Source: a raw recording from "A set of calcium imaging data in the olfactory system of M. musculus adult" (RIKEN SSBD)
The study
In vivo two-photon GCaMP imaging of the adult mouse olfactory system (sensory neuron cell bodies, their axon terminals in glomeruli, and mitral/tufted cells), comparing activity during nasal airflow and during odors at several dilutions.

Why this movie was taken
It is one trial of a concentration series with acetophenone and guaiacol, here acetophenone 1:100 (read from the file label). The mouse is living and tracheotomized, with artificial sniffing, one cycle per 0.6 s (inferred). GCaMP3 reports calcium in mitral/tufted cells, inferred to be dendrites in glomeruli. Both panels show the same 509 x 24 µm strip, 0.66 µm per pixel. Top: gray fluorescence, fixed contrast, lightly smoothed. Bottom: dF/F against the mean of 48-53 s, 4 µm blur: black no change, red +30%, yellow +80%, white +150% or more, blue -25%, cyan -50%. There are 207 frames, 0.106 s apart, each the mean of 3 scans, covering 48.0-69.8 s of a 73 s recording. Stimulus and breathing times are not recorded; odor onset at about 55 s is inferred from other sampled trials. There is no motion or bleaching correction, and detector offset is not subtracted, so movement or drift can also change the color.

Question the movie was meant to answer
Does fluorescence along the strip change around the odor period, and if so where, when and in which direction?

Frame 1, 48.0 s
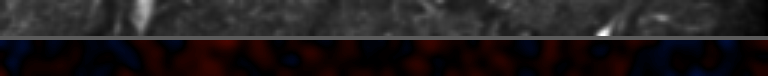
Mitral and tufted cells, the output neurons of the olfactory bulb, are being filmed here, probably at the apical dendrites they send into glomeruli. In each glomerulus, the axons of sensory neurons expressing one odorant receptor release glutamate onto these dendrites. Depolarization then admits calcium through NMDA receptors and voltage-gated channels, which brightens GCaMP3. Periglomerular, short-axon and granule cells inhibit the same output neurons, so an odor can lower their calcium as well as raise it. Artificial sniffing delivers air about every 0.6 s, and airflow alone is known to drive some sensory neurons mechanically, so the pre-odor state need not be silent. The trial asks which glomeruli acetophenone at 1:100, a fairly strong stimulus, excites or suppresses.

The circuit is now near its resting level, about 7 s before the inferred odor onset. Dim neuropil fills most of the strip, with a few brighter elongated profiles, probably dendrites or other strongly labelled processes; their brightness may reflect more indicator rather than more activity. Calcium departs only weakly from baseline, with faint patches of increase and decrease intermingled and no glomerulus-sized domain standing out. Such small differences could be sniff-linked activity, slight tissue movement or noise, which a single frame cannot separate.

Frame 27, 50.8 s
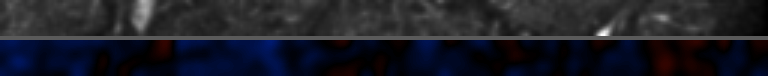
The output neurons rest between odors but already follow the nasal airflow. Their calcium rises and falls weakly with every artificial sniff, and no glomerulus-sized domain is lastingly excited or suppressed. GCaMP3 in most neuropil swings by about 5% either side of baseline every 0.6 s, with rises near 48.2, 48.7, 49.4, 49.9 and 50.5 s and dips between them. The slight dip at 50.8 s is one trough of this rhythm, so it is not evidence of inhibition.

Airflow can produce such a shared rhythm by driving many sensory neurons mechanically; in other mice, artificial sniffing evoked responses in about half of glomeruli, at strengths that differed between them (PMC13116878). The swing is likewise uneven here. It is clear in the far neuropil, between the upright process and the center, and beyond the oblique process, but nearly absent between the dark gap and the oblique process. That unevenness favors neural drive over movement of the whole tissue. Because the mouse breathes through its trachea, its own breathing should not follow the sniff, although air pulses could still nudge the tissue. An odor response must outlast and exceed this rhythm.

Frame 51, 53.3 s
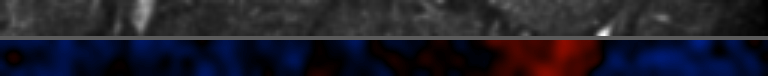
Output-neuron dendrites in one glomerulus-sized domain have probably begun to depolarize and admit calcium. Between 53.1 and 53.3 s, GCaMP3 rises to about 9% above baseline on average, and 14% at its peak, across roughly 60 µm of neuropil between a dark gap and the bright oblique process. That confinement fits one glomerulus whose dendrites share receptor-specific input. The neuropil on either side is in a trough at the same moment, so a shared movement or brightness shift is a poor explanation.

The rest of the strip keeps its 0.6 s rhythm, with dips at 50.9, 51.5, 52.0, 52.7 and 53.3 s. The dimming beside the active domain is simply the latest trough, so it is not evidence of lateral inhibition. This domain has scarcely joined the rhythm until now, and its rise is out of phase with it, so ordinary airflow drive does not explain the event well.

The rise also precedes the inferred 55 s odor onset. Either acetophenone arrived earlier than assumed, or this is a spontaneous burst; whether it persists will help decide.

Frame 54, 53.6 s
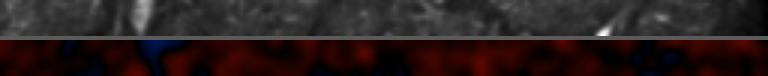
The output neurons of the glomerulus-sized domain do not sustain their rise. GCaMP3 there stays near 8% above baseline at 53.4 s, falls to about 4% by 53.6 s, and no longer stands out. Meanwhile the neuropil elsewhere swings from a trough to the next weak sniff-linked rise at 53.5 s.

So this was not the start of a lasting odor response. The time course, a rise over about 0.2 s and a fall by half over 0.2-0.3 s, is plausible for a short GCaMP3 transient after a burst of input. The sharply labelled processes hold their positions, and neighboring territories continue their usual rhythm, so a sideways shift does not explain it; a small local depth shift remains possible. The event did not follow the sniff cycle, which makes a brief spontaneous burst within one glomerulus the likelier reading, though a single occurrence cannot prove it. The slight dip at the bright upright process may reflect small displacement of a sharply labelled structure rather than local inhibition.

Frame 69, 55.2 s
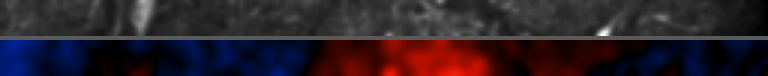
The output neurons of a central territory have now begun what is probably the odor response, their dendrites admitting calcium as receptor-matched sensory axons release glutamate. GCaMP3 stays near baseline there through 55.1 s, then climbs to roughly 20-25% above it across about 65 µm by 55.2 s, with weaker rises on both flanks. The core is about one glomerulus wide; the flanks may be neighboring glomeruli or out-of-focus light. Fine neuropil detail brightens while the bright processes hold their positions, so activity explains this better than movement, and the timing matches the inferred onset. The next sniff-linked upswing was due at about this moment, so the steep start fits odor arriving with one inhalation.

The core lies across the dark gap from the domain that flickered at 53.3 s, which now rises only weakly.

Weak rises at 53.5, 54.1 and 54.7 s continue the 0.6 s sniff rhythm. The dips beside the response belong to the trough at 55.0-55.1 s, so they do not yet show lateral inhibition.

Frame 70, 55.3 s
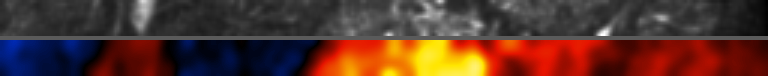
The output neurons of the central glomerulus are now strongly excited, and excitation has spread to neighboring territories. GCaMP3 in the core, about 50 µm wide, jumps from roughly 20-25% to 70-90% above baseline in about 0.1 s. Its fine dendritic profiles brighten in place, which a shift in depth would not easily produce. Synchronous sensory input, probably amplified by dendrite-to-dendrite excitation within the glomerulus, could drive so steep a rise.

The flank away from the dark gap reaches about 40-60%, and the domain across the gap about 25-30%. The latter is the one that flickered at 53.3 s. These weaker rises could reflect receptors less sensitive to acetophenone, or partly out-of-focus light. Beyond the oblique process, the 10-20% rise already exceeds the usual sniff swing of about 5%. The upright process and the slender process beside it also begin to brighten, by about 10-15%, so a second, separate site is responding.

Elsewhere on the opposite side, the neuropil stays slightly dim although its next sniff-linked rise was due at 55.3 s. One missed rise is only a hint of suppression.

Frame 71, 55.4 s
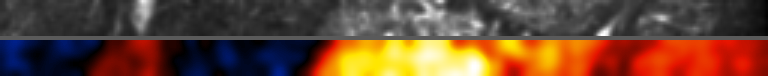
The odor response is still building and now recruits output neurons in more territories. In the core, dendritic calcium climbs further, with GCaMP3 at roughly 100-130% above baseline, and the flank away from the dark gap reaches about 70-100%. That flank is nearly catching up, so its earlier weakness partly reflected a lag, perhaps from slower sensory input. The domain across the gap rises to about 40-70%.

Beyond the oblique process, about 85 µm of neuropil climbs from 10-20% to roughly 30-40%. The weaker rise around the process itself argues against light simply spreading from the core and favors a separate, less strongly driven glomerulus. On the opposite side, the slender and upright processes hold a separate 10-20% rise, set apart from the core by unexcited neuropil.

Excitation from the core stops within about 15 µm on that side, as expected at a glomerular border. The neuropil beyond it stays about 3% below baseline through the moment when its sniff-linked rise should have appeared. It has not dimmed further, but missing that rise is the first sign that its airflow drive is being suppressed.

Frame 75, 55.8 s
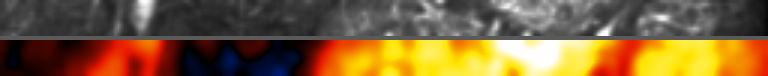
The output neurons respond with different timing in neighboring territories. In the domain across the dark gap, GCaMP3 climbs steadily from roughly 40-70% above baseline to 100-150% or more, making it the most strongly responding territory, while the core slips from about 100-130% to 80-100%. The earlier suggestion that this domain has less sensitive receptors now looks weak, since it was mainly later. Slower sensory recruitment or early local inhibition could delay it; the core's decline could be falling input between sniffs or feedback inhibition.

Beyond the oblique process, output neurons sag from about 34% at 55.4 s to 24% at 55.6 s, then jump to about 85% at 55.8 s. The second rise begins roughly one sniff after the first onset, so the second odor-laden inhalation probably drove it.

The slender process and neuropil beside the upright process have brightened in place from 55.3 s to about 30-40%, probably a weaker response. The far neuropil rises briefly to about 12% at 55.6 s, a little late and slightly larger than its usual sniff swing. Between upright process and core, the neuropil creeps from about 3% below baseline only back to baseline, without a clear sniff peak, so its airflow drive appears reduced.

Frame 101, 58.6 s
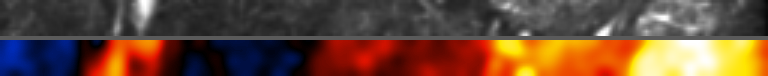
The output neurons now split into transient and sustained responders. In the core and its flank, GCaMP3 falls from about 60-85% above baseline to 30-35% by 56.8 s, then sags slowly to about 20%. Neighbors stay strongly active, so odor removal is an unlikely cause; sensory adaptation or feedback inhibition by periglomerular cells, including at the axon terminals, could cut the drive.

The domain across the gap peaks near 130-140% at 56.0-56.5 s and declines to about 60%. Beyond the oblique process, dendritic calcium climbs to about 145-160% by 56.5-57.2 s and then holds a plateau. It rides up and down by some 20-30 percentage points with every 0.6 s sniff, so each inhalation renews its excitation. Steady odor supply or weak adaptation might explain this long response.

The slender process peaks near 80% around 57.2-58.8 s, then varies. The far neuropil sinks below baseline from 56.3 s, most deeply (about 10-15%) toward its outer end. Its sniff-linked swing, about 5% before odor, has almost vanished while the plateau beyond the oblique process keeps pulsing. Loss of a rhythm is hard to blame on slow depth drift. It fits suppression: removal of airflow-driven input or lateral inhibition. In other mice, suppressed output-neuron calcium nearly always came with reduced glutamate input (PMC8059884), which favors the former.

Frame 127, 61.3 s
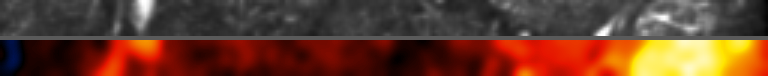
The odor is probably ending, and excited and suppressed territories react together. From 58.6 to 60.8 s the strong responders wane at different rates: in the domain across the gap, output-neuron GCaMP3 falls from roughly 60-80% above baseline to about 40%, and the core sinks to 10-20%. The slender process also declines after about 58.8 s. Beyond the oblique process, dendritic calcium holds its plateau, swinging between about 110% and 150% with each sniff.

Near 61.0 s this changes within one sniff. Beyond the oblique process, GCaMP3 drops to about 95% at 61.1 s, its lowest since 55.8 s, and the next rise reaches only 110%. At the same time the far neuropil, low and almost without pulses through 61.0 s, returns to baseline by 61.2 s, and the neuropil between upright process and core rises to about 11%, twice its pre-odor sniff peak. One event that weakens excitation and lifts suppression fits odor removal, so that the next inhalation carries clean or weaker air. Slow drift would not act so suddenly or in opposite directions.

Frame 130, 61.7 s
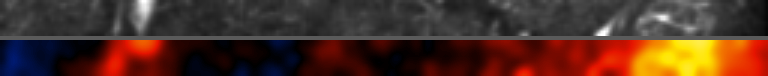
The output neurons lose excitation together, as expected if odor is clearing from the nose. In the last strongly active glomerulus, beyond the oblique process, GCaMP3 drops from roughly 110% above baseline at 61.4 s to about 73% at 61.7 s, and the domain across the dark gap falls from about 30% to 16%. This is also the falling phase of a sniff, so less drive arrives just as calcium clears. Yet the drop beyond the oblique process far exceeds the 10% lost in weakly responding neuropil, so waning sensory drive there is likely. The slender process and the neuropil beside the upright process ease to about 25%, having changed less steeply.

The far neuropil dips slightly, by about 3% on average and 5-9% toward its outer end, while the neuropil between upright process and core slips back to baseline. This is the trough of a returning 0.6 s rhythm and not a relapse, because the far neuropil does not sink to its earlier odor-period level. Its release from suppression therefore still stands, though the outer end lags. Output neurons there seem to be regaining airflow drive.

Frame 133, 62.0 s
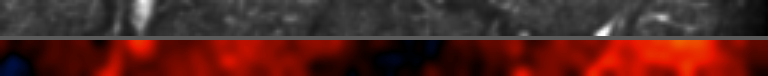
The last glomerulus is losing its excitation while previously quiet output-neuron neuropil becomes more active. Beyond the oblique process, GCaMP3 falls from about 73% above baseline to roughly 30%, and near 40% in its brightest part, in about 0.3 s. The domain across the dark gap stays near 15-18% and other neuropil rises, so a shared downswing cannot explain this continued fall. Its speed is plausible for GCaMP3 decaying after sensory drive drops sharply, as when odor clears.

Between the upright process and the core's flank, about 100 µm of neuropil climbs from baseline to about 15-17%, mostly by 61.9 s, and holds at 62.0 s. The core instead stays near baseline. This rise comes one sniff after the one at 61.4 s and is larger still, about three times the pre-odor sniff peaks, in neuropil that had lost most of its sniff-linked swing early in the odor. Each inhalation therefore again excites these output neurons, and more strongly than before odor. Release from inhibition could enlarge the airflow response; leftover odor at their receptors could too. The far neuropil also rises to about 5%, except at its outer edge.

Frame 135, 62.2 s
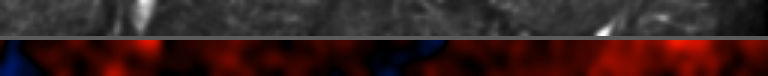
The last glomerulus is rapidly losing its excitation, its output-neuron dendrites clearing calcium faster than sensory input replaces it. Beyond the oblique process, GCaMP3 falls from roughly 30% above baseline to 15% within 0.2 s, leaving a patch near 25%. It has roughly halved every 0.2-0.3 s since 61.6 s, even through the sniff-linked rise elsewhere at 62.0 s, so inhalation no longer renews it. Uneven input or inhibition among the dendrites could explain the persistent patch.

Between the upright process and the core's flank, the neuropil drops from about 17% to 6%. This is the falling phase of the same 0.6 s rhythm, so each inhalation gives a short-lived excitation rather than a steady release.

The core stays within a few percent of baseline. It has also failed to join the last upswings, although it pulsed weakly with airflow before odor. Adaptation or inhibition following its strong excitation is possible, but the effect is small. The far neuropil's outer edge dims again, as part of the same trough.

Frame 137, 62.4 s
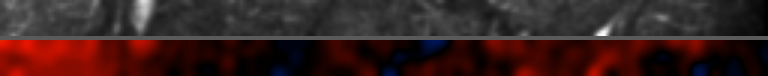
Output neurons in the far neuropil, beyond the slender process, have probably begun an excitatory response of their own just as the last odor-driven glomerulus falls quiet. GCaMP3 there rises from about 2% above baseline to 10% at 62.3 s and 20-25% at 62.4 s, across roughly 65 µm ending near the dark border beside the slender process. Fine dendritic profiles brighten in place while most other neuropil stays flat or dims, so a strip-wide upswing cannot explain it and local activity is more likely than depth movement. The rise coincides with the next inhalation, about two sniffs after this territory left its odor-period low, and is several times its usual sniff swing.

This territory was suppressed during the main response, so the rise could be rebound as inhibition lifts, or late sensory input after odor offset. A similar surge at the same moment in the trial with acetophenone at 1:300 supports a response locked to odor offset, rather than a chance event. Whether it outlasts a sniff is not yet clear.

Beyond the oblique process, most dendrites return to within about 10% of baseline, and the persistent outer patch fades too. The core stays near baseline.

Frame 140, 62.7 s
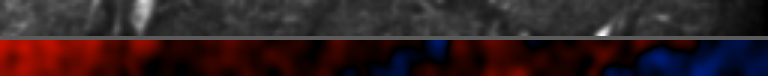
The last glomerulus to respond now slips below its pre-odor calcium level. Beyond the oblique process, output-neuron dendrites cross baseline at 62.5 s, and by 62.7 s GCaMP3 is about 5% low on average and up to 10% low in patches. The neuropil elsewhere rises weakly at 62.5-62.6 s, so a shared downswing cannot explain how this dip starts. It simply continues the decay from the response, past baseline. Adapted sensory neurons that no longer answer airflow, inhibition left by the strong response or an afterhyperpolarization could pull calcium below rest, but a local depth shift could still mimic a dip this small. The core stays near baseline and largely misses the upswing, although it was weakly sniff-driven before odor, which would fit reduced airflow drive in both former responders.

The far neuropil peaks at about 25% on average at 62.5 s, then eases to 18%. Its peak coincides with a weaker rise between upright process and core, one sniff after the last one, so inhalation probably contributes to its local excitation. It has not yet outlasted one sniff, leaving rebound or late input undecided.

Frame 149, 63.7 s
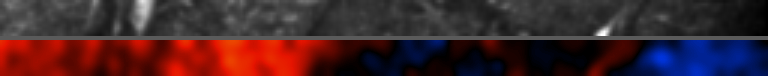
Output neurons between the upright process and the core's flank now show calcium surges paced by the sniff cycle, and the surges are growing. GCaMP3 falls to about baseline at 62.8 s, rises to about 25% above it at 63.2 s, sinks to about 6% by 63.5 s and jumps to roughly 30%, and 35-40% locally, at 63.7 s. The 0.6 s interval suggests inhalation-driven sensory input. The rise stops sharply at the flank, fine neuropil brightens in place and the core stays flat, so local glomerular activity explains it better than shared movement.

Lifting inhibition could enlarge airflow responses that were about five times smaller before odor. Late or lingering odor input is another possibility.

The far neuropil pulses similarly but stays above baseline across two cycles, so its excitation has outlasted one sniff.

Beyond the oblique process, GCaMP3 sinks to about 12% below baseline. It no longer follows the sniff, although it swung by about 5% with each one before odor. That loss of rhythm strengthens the case for lost airflow drive or post-excitatory suppression; depth drift could deepen the dip but would not silence the pulses.

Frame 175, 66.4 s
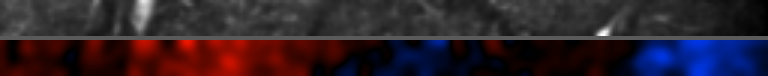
Output neurons between the upright process and the core's flank surge with every sniff, and the early growth has nearly levelled off. GCaMP3 peaks at about 28-30% above baseline at 63.7, 64.3, 65.0 and 65.6 s and at 36% (near 50% locally) at 66.1 s, with troughs of about 10-14% between, including the one at 66.4 s. Both peaks and troughs lie above the pre-odor range, so each inhalation drives a larger response on a raised floor. The far neuropil rises to 15-20% and falls to about 5-7% in phase. A shared airflow drive, still larger than before the odor, explains both better than rebound alone; lingering odor or reduced inhibition could enlarge it. The mouse breathes through its trachea, so its own breathing movements are an unlikely pacemaker.

The former strong responders barely join in. The core stays at or a few percent below baseline, and dendrites beyond the oblique process hold about 12-16% below it with almost no pulsing. Adapted sensory input or lasting inhibition, removing resting airflow-driven calcium, would fit; depth drift could deepen the dip but would not by itself abolish the rhythm.

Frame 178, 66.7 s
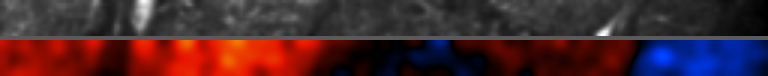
Output neurons between the upright process and the core's flank surge again, their dendrites admitting calcium in step with the next inhalation. GCaMP3 rises from about 15% above baseline at 66.4-66.5 s to 25% and then 31%, and 35-45% locally, by 66.7 s. This comes one 0.6 s sniff after the larger peak at 66.1 s, so the pacing holds without a missed cycle. The far neuropil climbs in phase to about 15-20%. Such a steep, repeatable rise fits synchronous sensory input better than slow rebound.

The domain across the dark gap, once a strong odor responder, rises weakly to about 8%. It hardly followed airflow before odor, so even this is slightly more than its resting drive. The core stays near or slightly below baseline, and dendrites beyond the oblique process remain about 15% low without following the upswing. Former strong responders therefore differ: airflow drive probably varies between glomeruli, or adaptation and inhibition last longer in some. Depth drift could still deepen the steady dip.

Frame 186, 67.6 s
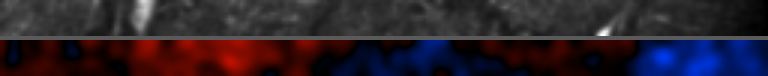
The output neurons between the upright process and the core's flank continue to surge with each sniff. GCaMP3 falls from about 31% above baseline at 66.8 s to 11% by 67.1 s, climbs again to 28% at 67.4 s and sinks to about 12% by 67.6 s. Peaks 0.6 s apart match one artificial sniff, so each inhalation probably delivers a volley of sensory input. The fine neuropil keeps the same pattern in peaks and troughs, which argues against the plane moving in and out of focus with each sniff. Breathing itself bypasses the nose through the tracheal opening, so it should not set this rhythm.

The far neuropil pulses in phase but more weakly the second time and returns near baseline, as does the weakly pulsing domain across the dark gap. The core stays slightly low, and dendrites beyond the oblique process remain about 15% below baseline without clear pulsing. Lasting inhibition or adapted input could hold that glomerulus down; depth drift could add to the dip.

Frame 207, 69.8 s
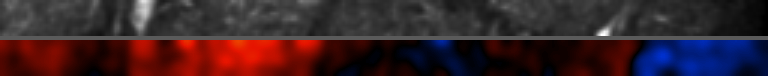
Output neurons between the upright process and the core's flank keep surging to the end, though the surges weaken slightly and have not returned to rest. GCaMP3 peaks at about 28% above baseline at 67.9 s, 24% at 68.6 s, 22% at 69.1 s and 26% at 69.7 s, with troughs near 7-10%, compared with 36% at 66.1 s. These peaks follow every 0.6 s sniff, so inhaled air probably still drives this territory. The far neuropil pulses in phase, more weakly, and its troughs now reach baseline, so its extra excitation is fading. Why these pulses exceed those before the odor remains open: lingering odor and reduced inhibition are both possible, and their slow waning would fit either.

Beyond the oblique process, dendrites hold steadily about 15% below baseline, now for over 6 s, and scarcely pulse, while the core stays only slightly low. Lost airflow drive, through adapted input or lasting inhibition, explains both the dip and the missing rhythm. Depth drift or a dilated overlying vessel absorbing light could deepen the dip but would not by themselves remove the pulses. The movie ends before recovery.

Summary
Mitral and tufted cell dendrites receive glutamate from receptor-matched sensory axons in glomeruli. Local interneurons shape the resulting calcium signal, which GCaMP3 reports. From 48.0 to 55.0 s most output-neuron neuropil pulsed by about 5% with each 0.6 s sniff, and one domain gave a brief local flicker at 53.3 s. At 55.2-55.4 s the central core surged to about 100-130% above baseline, joined by its flank. The domain across the dark gap reached 130-140% by 56.0-56.5 s. Dendrites beyond the oblique process jumped at 55.8 s, about one sniff after the core, reached a plateau near 145-160% by 56.5-57.2 s and pulsed on it with every sniff until about 61.0 s. The slender and upright processes responded more weakly from 55.3 s. Meanwhile the far neuropil sank below baseline and lost its sniff pulses, and the neuropil between upright process and core lost its early ones. Near 61.0-61.2 s excitation began to collapse and the far neuropil was released, which fits odor removal. Afterward the territory between upright process and core pulsed with every sniff, at about twice its pre-odor size on a raised floor, and the far neuropil surged at 62.4 s. Dendrites beyond the oblique process fell to about 15% below baseline and stopped pulsing. Differences in sensory drive, adaptation and inhibition probably produced this sequence.

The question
Yes: fluorescence changes around the inferred odor period, in both directions. Increases begin centrally at 55.2-55.4 s and spread to the domain across the gap and beyond the oblique process by 55.8 s, with a separate weaker site at the slender and upright processes. Decreases occur in the far neuropil, about 5% on average and 10-15% at its outer end (56.3-61.0 s), and later in the last responder (62.5-69.8 s). Its excitation and the far suppression both begin to end near 61.0-61.2 s. The far release falls within 0.2 s of this time in the four other odor trials compared, so an odor lasting about 6 s is likely. After it, formerly quiet neuropil pulses more strongly. The movie answers clearly where and when calcium changes, but only partly what causes it: odor timing is not recorded, and depth drift could still alter the size of the decreases.

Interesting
First, neighboring territories differ in delay and duration: the core fades within 2 s while dendrites beyond the oblique process hold a plateau renewed by each inhalation. This could reflect receptor sensitivity, adaptation or presynaptic inhibition. I am confident of the sequence, not its cause. Imaging sensory axon terminals and output dendrites together across dilutions, with and without GABA-B block, would help separate these.

Second, suppression shows as a lost sniff rhythm as well as dimming: in the far neuropil during odor, and in the last responder afterward. Movement could shift brightness but would not easily silence a rhythm in one place while others pulse. In the acetophenone trials the last responder's late dip and loss of pulses weaken with dilution, though a guaiacol 1:900 trial with an equally strong response left only a slight dip, so response size alone does not set it. In other mice, suppressed output-neuron calcium usually accompanied reduced glutamate input (PMC8059884), so lost sensory drive is a serious alternative to lateral inhibition. Confidence is moderate to high for suppression and low for mechanism. Imaging glutamate release and calcium together, with a blank odor, would test it.

Third, territories weakly involved in the main response later pulse about twice as strongly as before odor, in all five trials and with either odor. Lingering odor or disinhibition could enlarge the pulses; breathing movement is unlikely because the mouse breathes through its trachea. Confidence is high for sniff pacing and low for mechanism. Pausing airflow after odor and measuring odor with a photoionization detector would help distinguish them.

